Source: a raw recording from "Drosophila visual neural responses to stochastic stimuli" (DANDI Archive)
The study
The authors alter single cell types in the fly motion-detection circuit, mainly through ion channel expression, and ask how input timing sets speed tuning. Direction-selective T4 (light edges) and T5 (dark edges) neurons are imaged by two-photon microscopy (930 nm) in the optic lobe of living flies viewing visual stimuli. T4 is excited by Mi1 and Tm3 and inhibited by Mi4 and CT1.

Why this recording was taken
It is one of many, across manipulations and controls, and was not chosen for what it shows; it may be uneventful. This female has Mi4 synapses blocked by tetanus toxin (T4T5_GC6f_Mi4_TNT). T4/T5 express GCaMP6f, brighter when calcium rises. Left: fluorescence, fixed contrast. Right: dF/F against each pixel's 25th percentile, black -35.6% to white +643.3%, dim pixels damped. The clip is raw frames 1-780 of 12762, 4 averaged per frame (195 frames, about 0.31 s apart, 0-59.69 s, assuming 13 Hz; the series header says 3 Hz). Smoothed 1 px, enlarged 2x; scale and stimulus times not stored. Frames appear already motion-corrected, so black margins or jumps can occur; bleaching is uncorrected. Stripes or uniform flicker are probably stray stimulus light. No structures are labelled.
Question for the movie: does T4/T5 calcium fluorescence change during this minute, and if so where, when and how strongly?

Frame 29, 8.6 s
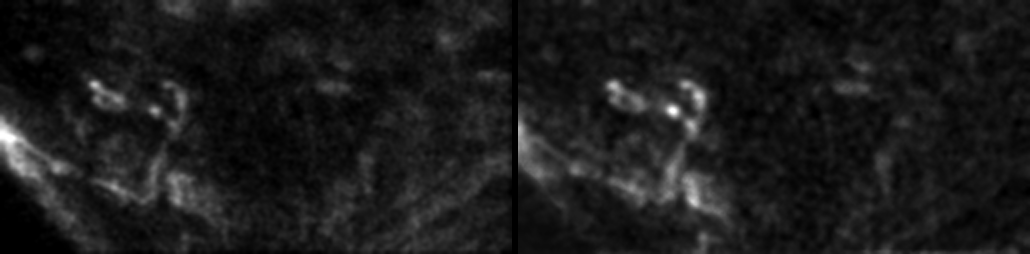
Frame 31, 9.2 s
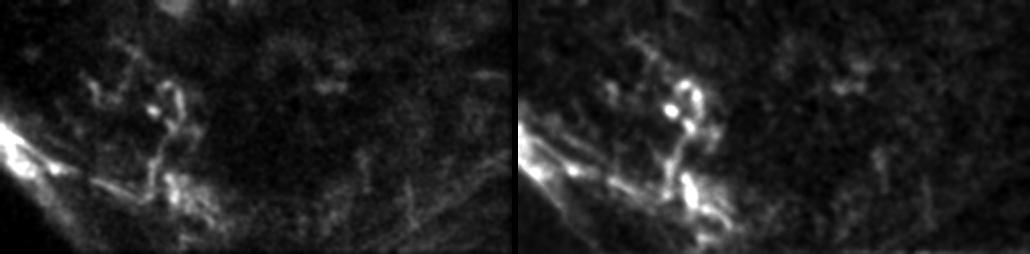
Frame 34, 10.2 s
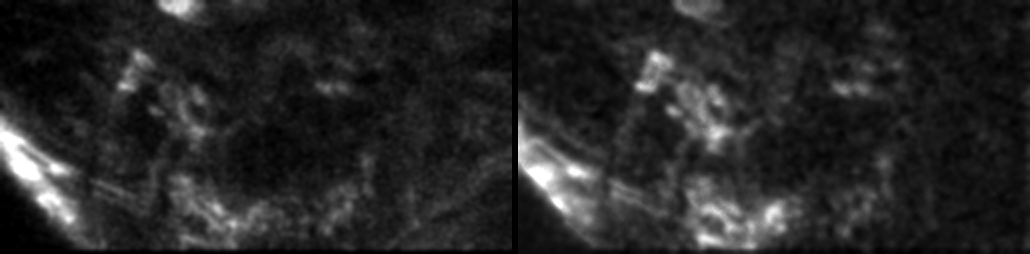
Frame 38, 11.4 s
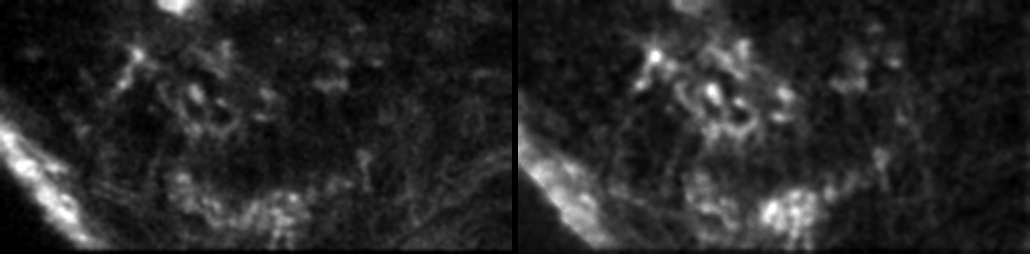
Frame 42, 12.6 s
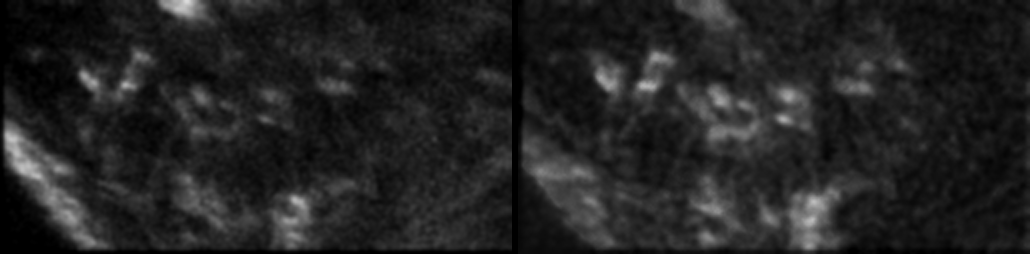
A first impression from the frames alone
A far process joins the near-edge phase almost without delay and stays raised, at about the place where the opposite phase begins. Seen: a flat, bar-like process far from the edge band is faint at 8.3 s, clear at 8.6-9.2 s and visible until about 17 s. It returns at 33.8-39 s and 59 s. It lies at or very near the rounded spot active at 0.3, 23.7 and 47.7 s. The notes stress an advance away from the edge band, but this distant process rises with the first near-edge processes, so one edge crossing columns is not enough. Inference: two differently tuned T4/T5 terminals share a column, or the stimulus drives several places at once. It is also a second long-lasting process besides the beaded one.

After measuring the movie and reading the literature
Overlapping fly motion-cell processes active at different times
In one fly, a bar-shaped nerve-cell process lit up each of the three times the screen apparently brightened, while a rounded one overlapping it stayed almost silent then and lit up when the screen darkened; the bar may also have responded weakly to darkening.

T4 cells report moving light edges and T5 cells dark ones. Both carry GCaMP6f here, in a fly with Mi4 output blocked. Two tests decide less than I would like. The stimulus is not stored, so cell type and direction tuning are untested. And the bar is not clean: in the dark phases its ends gain 541-771 raw units, more than the 400-481 of the bright phases, partly through blur from the brighter spot.

The observation itself holds. A bar-like process far from the edge band rises within about two frames of the near-edge group in 3 of 3 near phases. In the 2 complete ones it stays above half its peak for 8.9 and 6.5 s, against 3.4 s for the edge band. A rounded spot overlaps it. With the tested cycle left out of the templates, the spot is nearly absent in 3 of 3 near phases (weight 0-33 against 764-888 for the bar). The bar is absent in 2 of 3 early far phases and present in 2 of 2 late ones. Texture elsewhere changes no more between phases than within them, so focus locked to phase is unlikely, though slow drift and a phase-linked shift of 2-4 px exist. Averaging and smoothing may blend the two but would not make them alternate.

The reader argued that one edge crossing columns is not enough. That depends on the front. A left-to-right fit makes the bar 2.6-3.2 s early in the first cycle but under 1 s early in the second; a plane through the field makes it 1.0 and 0.4 s early. Image position is a poor guide to timing in these movies, so early joining is no strong anomaly.

In 5 of 5 other movies the darkest pixels rise during the same two periods, about 14-22 and 37-46 s, largely whatever the local brightness. That is best read as stray screen light. Near phases then match brightening and far phases darkening. The same test in this movie is inconclusive, so the match is inferred from the shared clock.

The best account is ordinary: two overlapping processes, one silent to brightening and one that answers it, plausibly T5 and T4. A branched cell or opposite direction tuning is not excluded, and a shared column is not shown. T4 and T5 terminals share layers (PMC5582866). The nearest paper opened separates such terminals by contrast in the same kind of recording (PMC13211874). What is left as new is one pair in one fly. The source paper could not be opened.

The bar is not a sustained response: it fails in cycle 2. The beaded process remains a weak lead, seen as one cluster in this fly; sustained tiles occur in two of three Mi4-TNT flies, but with one control.

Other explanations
1. One process at changing focus or shift. Focus test: texture of three weakly active regions correlates 0.69-0.84 between near and far phases, inside the 0.58-0.91 found between same-phase pairs, so no focus change locked to phase. Against my reading: slow drift exists (far1-far2 r 0.58 at the right fibres), and the registration shift does differ with phase (+0.8 and +1.9 px near, -1.8 and -1.0 px far), though this could be activity biasing registration and is too small to turn a bar into a spot. 0.08.
2. One branched cell whose branches respond differently. Not excluded; the bar's late far-phase signal fits it. 0.15.
3. Opposite-direction terminals, as the reader inferred. Not testable without the stimulus; contrast separates the phases without it. 0.15 as the main cause.
4. Several sites driven at once by one edge. Compatible: a weak patch near (345,190) has a half-rise of 9.1 s in near1. 0.5 as the reason for the early onset.
5. Bar follows total screen brightness: r 0.23 with the leak trace, against 0.81 for the beaded process. 0.08.
6. Stray light in the bar: it gains about 500-650 units; the leak is 15-50 units in four movies and about 145 in the brightest. 0.01.

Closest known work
Nearest: PMC13211874 (opened, passages). Same: T4/T5 recordings start with ON and OFF edges moving in four directions, and single T4 and T5 terminals are separated by contrast, direction and position. Differs: C2/C3 block, 20 deg/s edges. Left as new: only this one pair in a Mi4-TNT fly, a small example.
PMC5582866 (opened, passages): T4 (ON) and T5 (OFF) subtypes share the four lobula plate layers. Explains neighbours of opposite contrast; local spots, no Mi4 block.
PMC10673857 (opened, passages): T4 regions have small OFF responses and regions likely hold several cells. Fits the bar's dark-phase signal; uses expanding UV and green discs.
PMC5047565 (search opening only, not opened): T4/T5 terminals mapped by direction in the lobula plate.

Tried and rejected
Corrected after checking: my earlier text cited the bar as a sustained response and said no non-TNT fly had a sustained tile; a check contradicts both. Main-movie screen light: corner is clipped near the display floor of 91 and five other regions disagree. Dark-phase tiles adjoining brightening-phase tiles (main 411/451; others 241/250, 2/6, 237/242, 142/190, 208/215): tiles of both kinds are dense and no chance level was computed, so not used as evidence. Near3 upper-band front fit: residual 0.73 s and reversed slope, not used. Near-uniform leak is not exact in every movie (control +20.7 to +13.5 from dim to bright pixels; brightest quintile higher in two). First registration call failed and was redone. 
Processing: each frame averages 4 raw frames, so onsets finer than 0.31 s are lost; smoothing, 2x enlargement and optical depth can merge neighbours and could produce the bar's apparent dark-phase signal, but not two shapes alternating. The excerpt is the first minute of about 16, with two complete near phases, so direction repeats are missing. Unaveraged frames were not available.

